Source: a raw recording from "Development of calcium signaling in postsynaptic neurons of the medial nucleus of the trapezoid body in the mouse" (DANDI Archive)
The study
The medial nucleus of the trapezoid body (MNTB) is an auditory brainstem relay of glycinergic neurons, each driven by a giant glutamatergic synapse, the calyx of Held. The authors image calcium in brainstem slices from mice aged one day to three weeks (hearing starts at about day 12) while giving receptor agonists or trains of electrical stimuli.

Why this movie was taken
It is one of many recordings across ages and drugs, not chosen for what it shows, and may be uneventful. Slice from a female mouse, postnatal day 14; AMPA, agonist of AMPA-type glutamate receptors, is applied, but time and dose are not stored. Widefield GCaMP fluorescence (brighter when calcium rises). Left: fluorescence, fixed contrast, not bleach-corrected. Right: dF/F against the first 40 s, roughly corrected for bleaching using the last 40 s, so slow or lasting changes are unreliable; dark grey is no change, black -4.3%, white +13%. Motion is not corrected: paired light and dark edges suggest movement, slowly darkening cells may be bleaching, and bands or uniform shifts may be optical. 100 frames, about 6 s apart (every second raw frame), 0 to 595.1 s. Pixels binned 4x4; scale unknown; view may be rotated or mirrored.

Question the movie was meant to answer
Does calcium change in MNTB cells at this age when AMPA is applied, and if so when, where and in how many cells?

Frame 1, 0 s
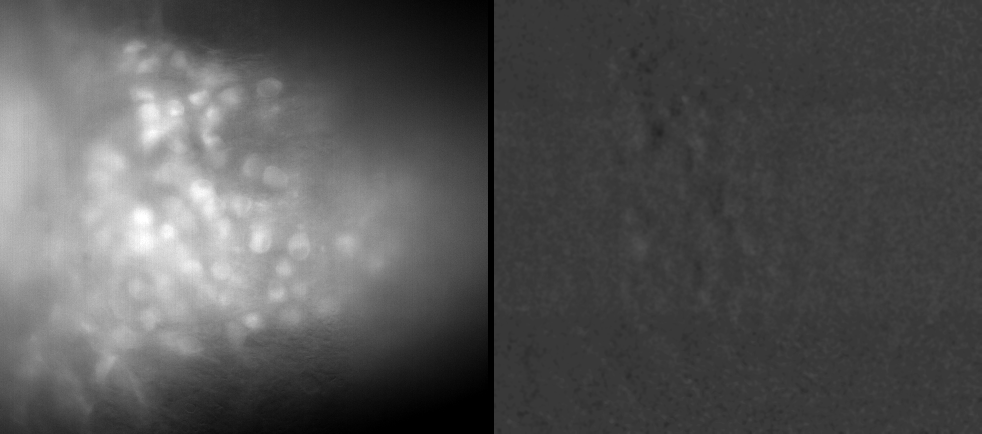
The MNTB here is a cluster of several dozen rounded principal-cell bodies, packed among out-of-focus fluorescent neuropil, with a few fibre-like processes at one edge of the group. In the intact brainstem, each of these glycinergic neurons is driven by one calyx of Held, whose glutamate opens mainly AMPA receptors. The resulting depolarisation opens voltage-gated calcium channels, and AMPA receptors lacking GluA2 can also pass calcium directly. Buffers, pumps and exchangers then clear it. Bath AMPA bypasses the calyx and tests the postsynaptic side of this chain. At P14, just after hearing onset, other work shows that MNTB neurons have strong low-threshold potassium currents and fast-gating AMPA receptors, which could limit the calcium rise during sustained agonist.

For now the cells appear to be at rest: the dF/F map is almost flat across the nucleus, with only small, faint light and dark patches and no group of somata lighting up together. Cells differ in baseline brightness, but this probably mixes GCaMP expression, depth and resting calcium, so it does not rank their activity. Some somata have a bright rim and dimmer centre, as expected if GCaMP is largely kept out of the nucleus; a few that look filled could hold indicator in the nucleus or lie out of focus.

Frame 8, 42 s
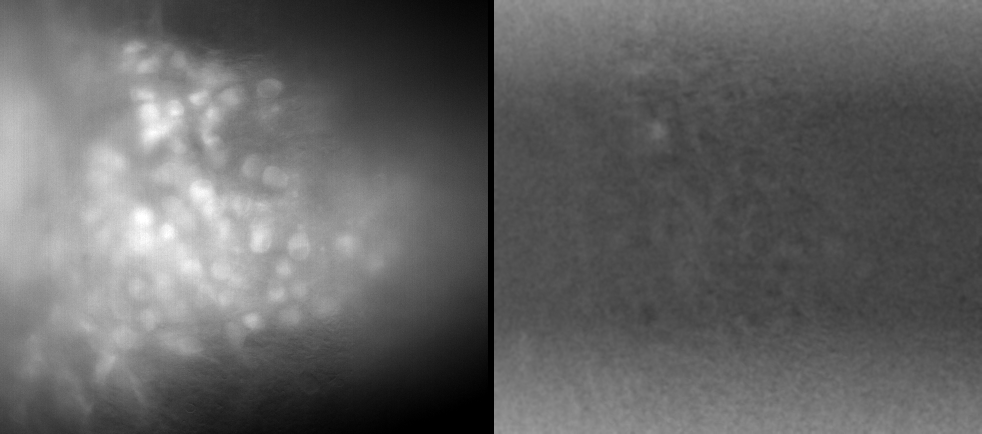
Most MNTB neurons stay near resting calcium over these 42 s, but one small spot, about the size of a soma and within the dense group of bright cells near one edge of the nucleus, gives a single brief rise. It sits below its own average through 12 s, climbs by about 3% between 12 and 30 s, and has begun to fall by 42 s. Because dF/F is measured against these same 40 s, the early dark patch and later bright one are one event; the dark patch there in the first note was its start, not random unevenness.

A rise over roughly 20 s that then turns over suggests a short bout of calcium entry or store release with clearance taking over, in one neuron or perhaps in glia. Bath AMPA reaching the nucleus should engage many neurons, so this is probably spontaneous. The relief-like edges at 36 s fit slight tissue movement, and the broad bands are optical, so neither shows cells being recruited.

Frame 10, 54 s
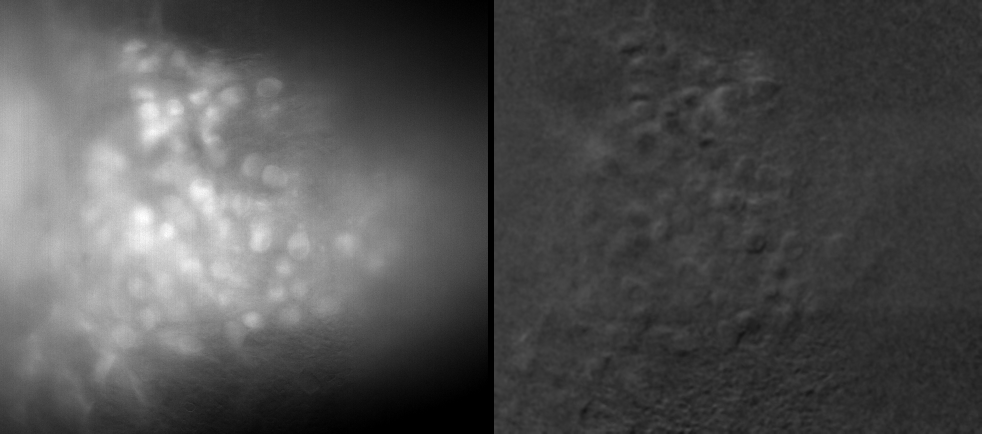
The MNTB neurons still show no shared calcium rise; what happens over these 12 s is that the tissue moves. By 48 s, and more strongly at 54 s, many somata have a light edge paired with a dark one, and the unlabelled-looking tissue beside the nucleus takes on the same relief. Calcium entering through AMPA receptors or voltage-gated channels should instead fill cell bodies with a one-sided increase. A few somata in the dense group look light over much of their area at 54 s, but they sit among the strongest paired edges, so they cannot be counted as responders.

The single spot that rose between 12 and 30 s keeps dimming and has lost roughly 40% of its rise by 54 s. Its fall began while the tissue had moved by only a tiny fraction of a soma's width, so clearance of calcium from one cell is likelier than drift, though focus change could contribute. The shift could come from a change in bath flow or slow settling of the slice; it does not show that AMPA has arrived.

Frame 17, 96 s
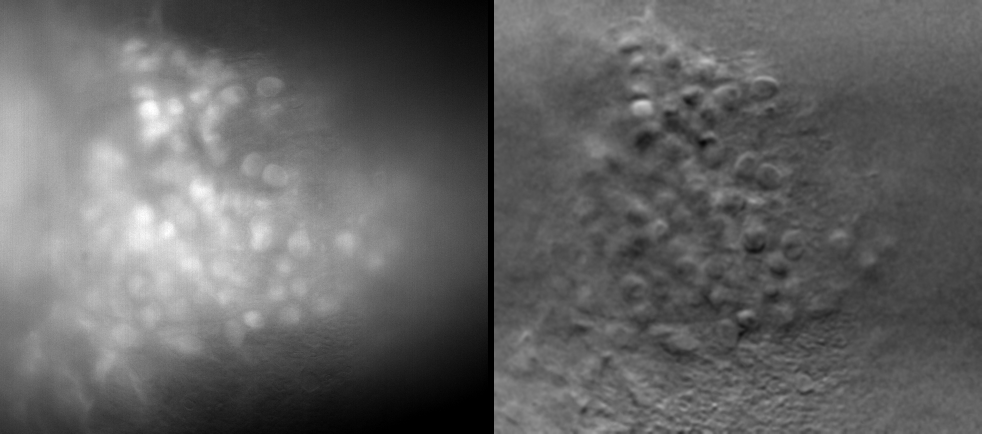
One MNTB neuron now shows the most convincing calcium rise so far, while the rest of the nucleus is still not recruited. A soma in the dense cluster, unremarkable at 72 s, is clearly brighter at 84 s in both fluorescence and dF/F, and stays several percent up through 96 s. The increase fills much of the cell body and appears while neighbouring motion edges change little, so shift alone is unlikely. Lasting at least 12 s, it suggests continued calcium entry or slow clearance, perhaps from sustained depolarisation. It could be spontaneous or an early AMPA response; one cell cannot decide.

A diffuse patch at the nucleus margin, faint at 54 s, strengthens around 66–72 s and then weakens, perhaps an out-of-focus cell or neuropil. Most other somata keep paired or ring-like edges, consistent with a persistent displacement or focus change. The field-wide rises at 66 and 90–96 s include tissue outside the nucleus and are probably optical, not a population response.

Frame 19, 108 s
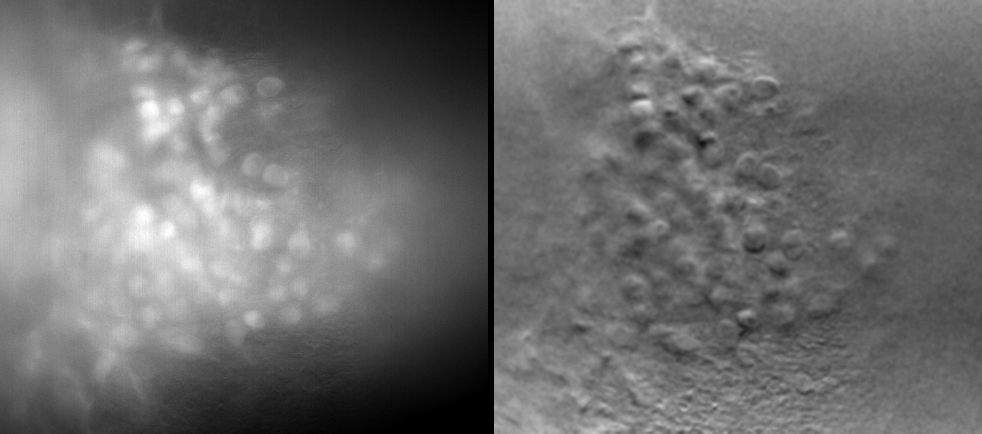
The nucleus is still not responding as a population from 96 to 108 s; the one soma that had brightened stays raised but is fading. It is light across most of its body at 96 and 102 s. By 108 s it has dimmed by about a fifth, and the light looks strongest along one edge, beside a dark band. Allowing for the slice's shift, however, the signal still fills most of the cell body, so the edge is mainly displacement laid over a real calcium rise. The rise has lasted more than 20 s and is declining slowly, which fits calcium extrusion gradually overtaking entry.

The diffuse patch at the nucleus margin fades slowly in step with this, as an out-of-focus cell recovering would. Other somata keep the same paired or ring-like edges, with no one-sided filling. If AMPA has reached these neurons, it has not yet produced a detectable shared calcium load; more probably it has not arrived.

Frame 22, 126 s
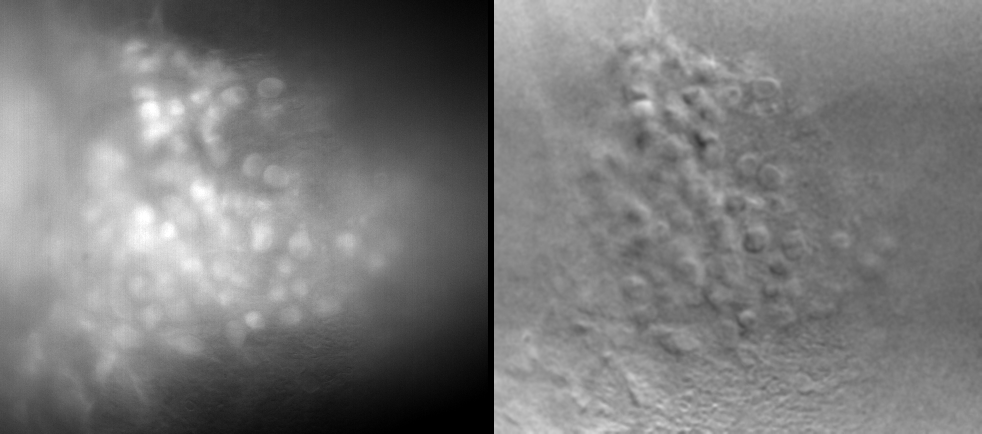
The MNTB neurons still show no shared calcium rise between 108 and 126 s; the main change is that the slice partly settles back toward its starting position or focus. The paired edges on somata and the relief in the tissue beside the nucleus fade together, mostly between 114 and 120 s, and stay weaker at 126 s. Calcium extrusion would dim cell interiors individually, not flatten cells and surrounding tissue in step, so this supports the earlier reading of displacement.

One soma in the dense cluster keeps a light patch next to a dark band while many neighbouring edges weaken. Slightly raised calcium is possible, but the paired edge leaves shift as a rival explanation. A diffuse light streak through the middle of the nucleus is also bordered by dark edges and does not fill individual cell bodies. The brightening at 126 s extends outside the nucleus, so it is probably optical. Nothing here shows that AMPA has arrived.

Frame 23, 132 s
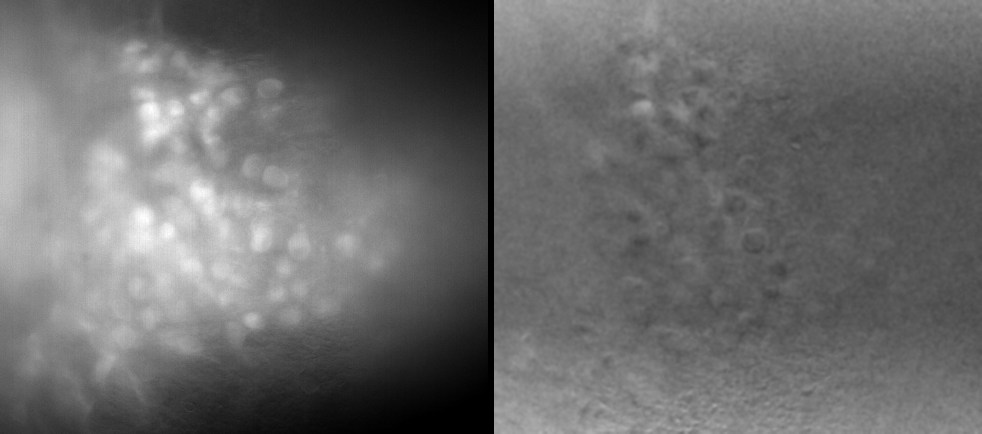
The MNTB population remains near rest at 132 s, with the tissue now closer to its baseline position or focus: most of the paired edges and rings on somata flatten together within one 6 s step. This clears away much of the displacement signal and leaves one soma in the dense cluster that still stands out. Its light patch persists while the dark band beside it nearly disappears, so modestly raised calcium is now more likely than at 126 s, although a residual shift or changed focus could still contribute. Sustained weak depolarisation or slow extrusion could hold calcium up in a single cell; neither is shown.

A fainter patch beside it, and the diffuse one at the nucleus margin, are too weak to count as responses. A few dark spots persist, perhaps from bleaching or residual focus change. The broad dimming extends beyond the nucleus and is probably optical rather than calcium clearance. There is still no sign of AMPA recruiting the neurons together.

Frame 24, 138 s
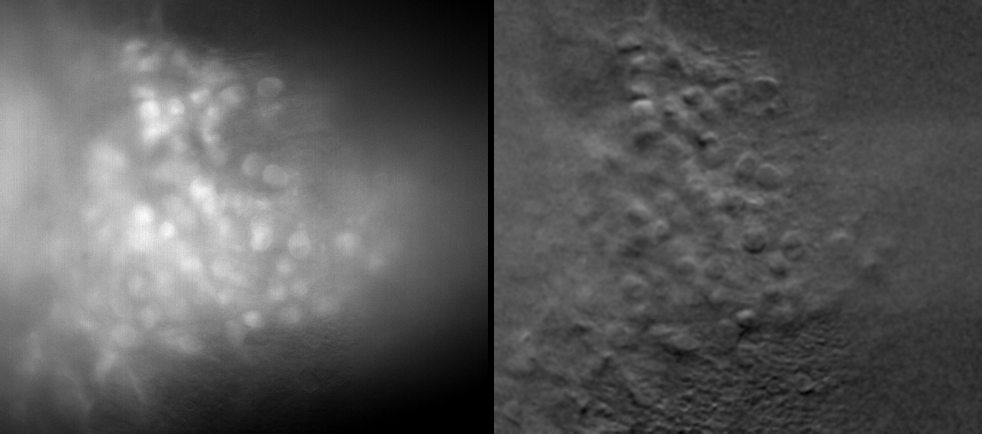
The slice moves again between 132 and 138 s, and the MNTB neurons show no shared calcium rise that can be separated from this movement. Within one 6 s step, somata across the nucleus regain a light edge on one side and a dark edge on the opposite side, mostly in the same orientation, and the neighbouring tissue without bright somata takes on strong relief. Such a coherent pattern fits a small sideways shift of the whole slice, perhaps with some focus change; calcium entry would raise the signal across cell bodies without a matching dark side. The settling at 126–132 s was therefore temporary. Repeated shifts probably reflect bath flow or an unstable slice, and do not date the arrival of AMPA.

The soma in the dense cluster that stood out at 132 s is still light, but its neighbours now have similar paired edges, so its modest calcium elevation can be neither confirmed nor excluded. A small soma at the nucleus margin also looks bright, but its adjoining dark side makes displacement the likelier cause.

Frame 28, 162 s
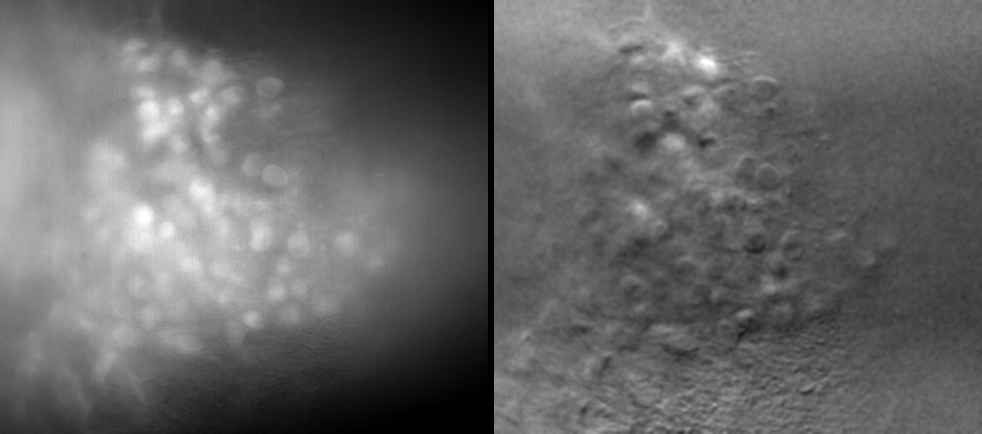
Several MNTB neurons now raise calcium one after another, the first multi-cell activity in this recording. At 150 s a bright soma in the middle of the nucleus lights up, along with a smaller one near the opposite margin. The first stays raised through 162 s, while the second starts to fade. A diffuse, soma-sized patch in the dense cluster is faint at 150 s, peaks at 156 s and has already lost half its rise by 162 s. By then another cell nearby has risen, and one or two sites at the cluster's outer edge, faint at 156 s, become the strongest signal yet, near 5%. These increases have no matching dark side, and the paired edges on neighbouring somata barely change, so displacement cannot easily explain them.

The staggered onsets could reflect AMPA reaching cells at different depths, or neurons crossing the threshold for voltage-gated calcium entry at different times. This is probably an early AMPA response, but spontaneous or network activity remains possible, and most somata are still not recruited. The whole-field brightness swings extend beyond the nucleus and are probably optical.

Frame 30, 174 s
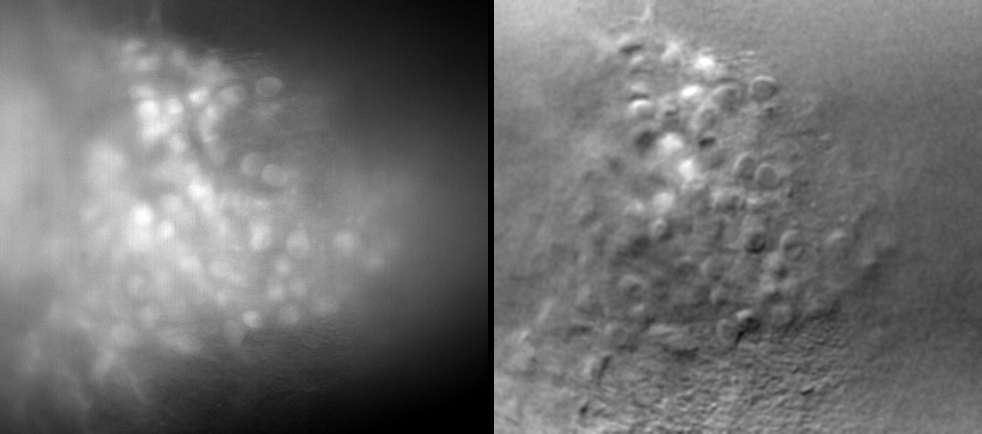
Calcium rises continue to pass from cell to cell in this part of the MNTB, with new somata joining while earlier ones recover. The diffuse patch that peaked in the dense cluster at 156 s is nearly gone by 168 s. The soma beyond it that began at 162 s strengthens, and a neighbour toward the middle of the nucleus lights up at 168 s; both stay raised at 174 s. Another soma, nearer the cluster's outer edge, starts at 168 s and is compact and bright by 174 s, when one more, in mid-nucleus, also becomes clear. The mid-nucleus soma that led at 150 s, right beside it, fades over these 12 s, so its elevation lasted about 20 s. The outer-edge site remains high.

A diffuse glow also begins to build among these cells, while tissue beside the nucleus does not share it, so out-of-focus cells or neuropil are probably joining. Staggered rises that can end individually suggest that each cell crosses its own threshold for calcium entry, then recovers as entry weakens and pumps catch up. Uneven AMPA arrival with receptor desensitisation or potassium-current braking could produce this, but so could spontaneous or glial activity. Much of the nucleus remains unrecruited, and its sharper paired edges at 174 s indicate renewed movement.

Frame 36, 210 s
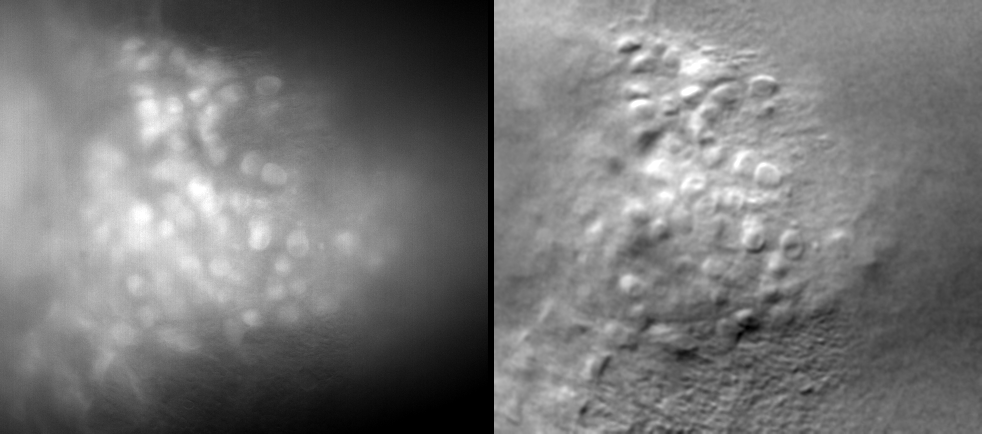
Calcium now rises across the nucleus as a whole, as a diffuse glow beneath brief rises in single cells. The glow builds first in the dense cluster, which has gained about 2.5% by 180 s while the far side has gained less than 1%; by 210 s mid-nucleus is up by about 4% and the far side by 2–3%, with little change in tissue beside the nucleus. Out-of-focus somata and neuropil probably supply it, so more cells are engaged than can be seen sharply.

Above it, individual cells stay out of step. In the dense cluster, a soma begins to rise at 180 s and peaks around 186–192 s, and one near the outer edge peaks near 204 s. A small soma on the far side rises at 180–186 s, then fades; a larger neighbour fills in by 192 s and dims by 204 s. A mid-nucleus soma peaks near 198–204 s, and others on the opposite flank rise from 198 s and remain bright. At 210 s two rimmed somata begin to brighten, although edges sharpen with movement at the same time.

A glow spreading across the nucleus strengthens the case for drug arriving unevenly: AMPA probably depolarises cells at different times, with desensitisation, potassium currents and extrusion ending the early rises. Network activity could look similar.

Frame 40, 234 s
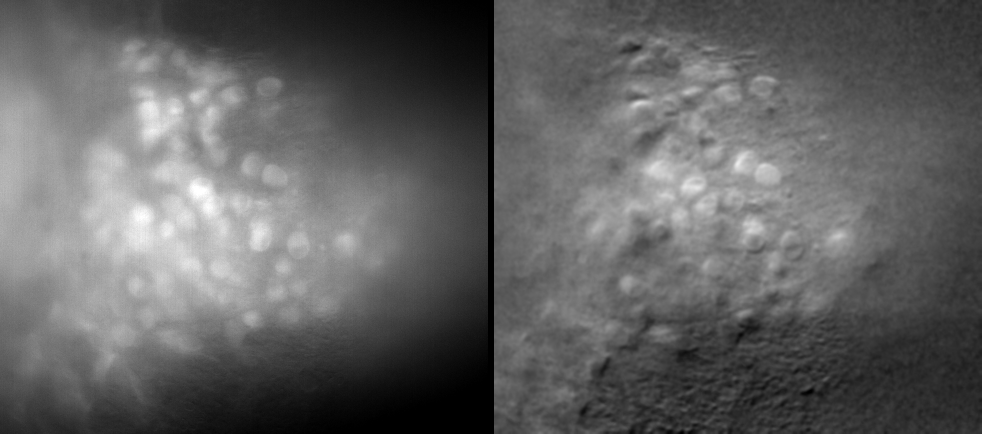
The MNTB's shared calcium rise reaches its height here, and neighbouring neurons in mid-nucleus hold raised calcium together. The diffuse glow in mid-nucleus peaks near 216 s, at about 4–5% above its level before the response, and the far side follows near 228 s, while the dense cluster, which rose first, is already declining. This order suggests that the drive reached the dense cluster first, probably as AMPA penetrated the slice, although differences in cell sensitivity could give the same sequence.

The two adjoining somata that were mostly rim-bright at 210 s fill in by 216–222 s and stay raised at 234 s, while edges on other cells weaken, so these are real calcium rises. Toward the middle, one soma stays raised throughout, others become clear between 216 and 228 s, and a soma at the far margin, with a diffuse halo, strengthens at 228–234 s. Elevations of about 20 s or more suggest that entry continues to balance extrusion, probably through AMPA-driven depolarisation, with direct receptor entry possible; slow clearance could also contribute. Some somata show no rise of their own above the glow. The broad darkening from 222 s includes tissue outside the nucleus, so it is mostly optical and does not show general recovery.

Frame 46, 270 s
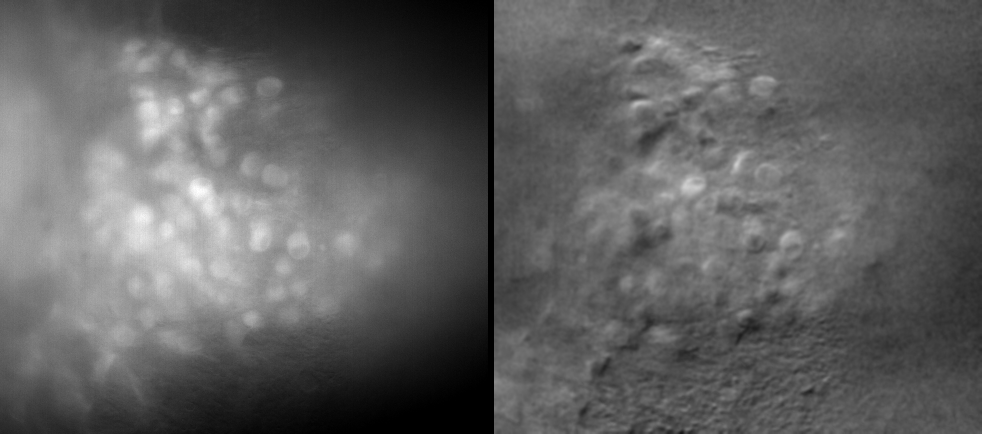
The MNTB's response is winding down overall, but several neurons still join late. The diffuse glow has fallen by more than half in the dense cluster by 270 s and by about a third in mid-nucleus, while the far side holds most of its rise. The two adjoining somata dim gradually from 240 s and are mostly back to rims or edges by 264–270 s, so they stayed raised for about 40 s. Several mid-nucleus cells and the haloed soma near the far margin also fade. Paired edges on other somata change little, so calcium recovery explains this better than tissue movement.

Against this trend, a rimmed soma between mid-nucleus and the far margin begins to rise around 240 s and fills by 246–252 s. A large soma beside the dense cluster fills over 234–252 s, another at the cluster's outer edge rises over the same period, and a bright mid-nucleus soma keeps climbing until about 252 s; all remain raised at 270 s. Most cells are therefore probably extruding calcium as entry weakens through AMPA receptor desensitisation, potassium-current braking or falling agonist, while a few still have enough entry to balance removal. The movie cannot separate these, and the late risers argue against AMPA simply having washed out everywhere.

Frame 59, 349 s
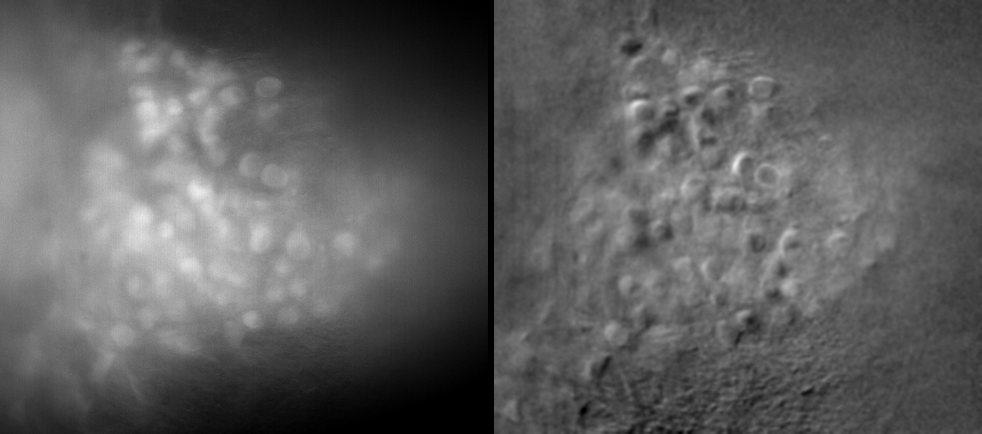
Most of the MNTB's raised neurons now recover, but one soma in the dense cluster has a clear calcium rise of its own. It begins to brighten around 270–277 s, fills to about 4% at 295–307 s and has lost half of that by about 337 s, with no matching dark side. It lies close to cells that responded more than a minute earlier, so some cells still cross their threshold while their neighbours have recovered.

The bright mid-nucleus soma that had outlasted the others is still light at 283 s, falls past half its rise near 313–318 s and ends as little more than a rim. The late riser nearer the far margin loses its filled interior by about 295–313 s, leaving a one-sided crescent. Calcium extrusion is probably outpacing entry in both cells as AMPA drive weakens through desensitisation, potassium-current braking or washout, though a focus change could add to the fading. The diffuse glow keeps declining in the dense cluster and mid-nucleus; it lingers on the far side, where the rough bleaching correction makes a lasting rise uncertain.

A few small somata, including one near the late riser and one at the nucleus's lower edge, grow lighter by 1–2% to 349 s. They fill rather than form paired edges, so slow small calcium loads are possible, but focus drift is not excluded. The persistent dark somata do not establish calcium below rest.

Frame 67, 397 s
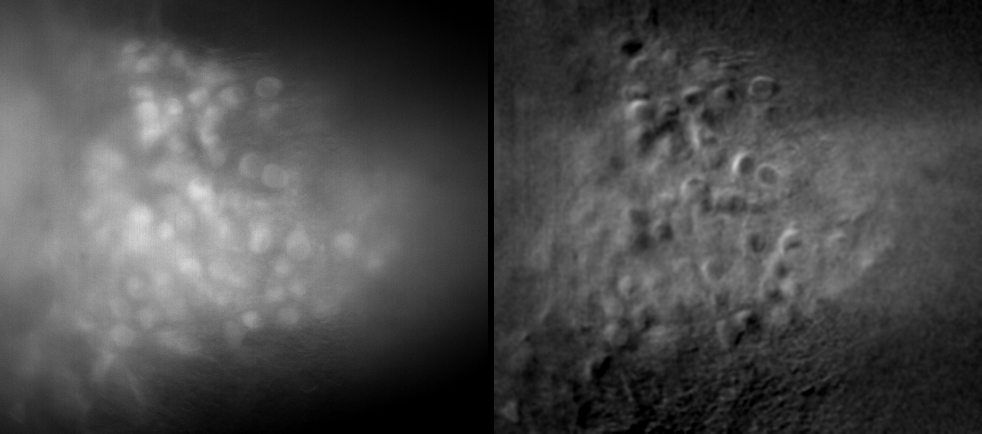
The MNTB neurons that led the response stay quiet from 349 to 397 s, with rims or crescents and no refilling, and there is no second wave of recruitment. This suggests that calcium entry no longer outpaces extrusion in most somata, through desensitisation, potassium-current braking or loss of agonist, which this movie cannot separate.

Small single-cell changes continue. The two small somata that were growing lighter at 349 s stop rising: the one at the nucleus's lower edge holds its contrast even as the darkening spreads over it, and the one near the late riser weakens slowly. A soma-sized patch just inside the lower-edge cell brightens by about 1.5% between 373 and 397 s. It could be a small calcium rise in one out-of-focus cell, but it is too weak and too isolated to signal renewed AMPA drive.

The darkening on both flanks from 391 s includes tissue outside the nucleus and follows a broad band, so it is probably optical and not calcium falling below rest.

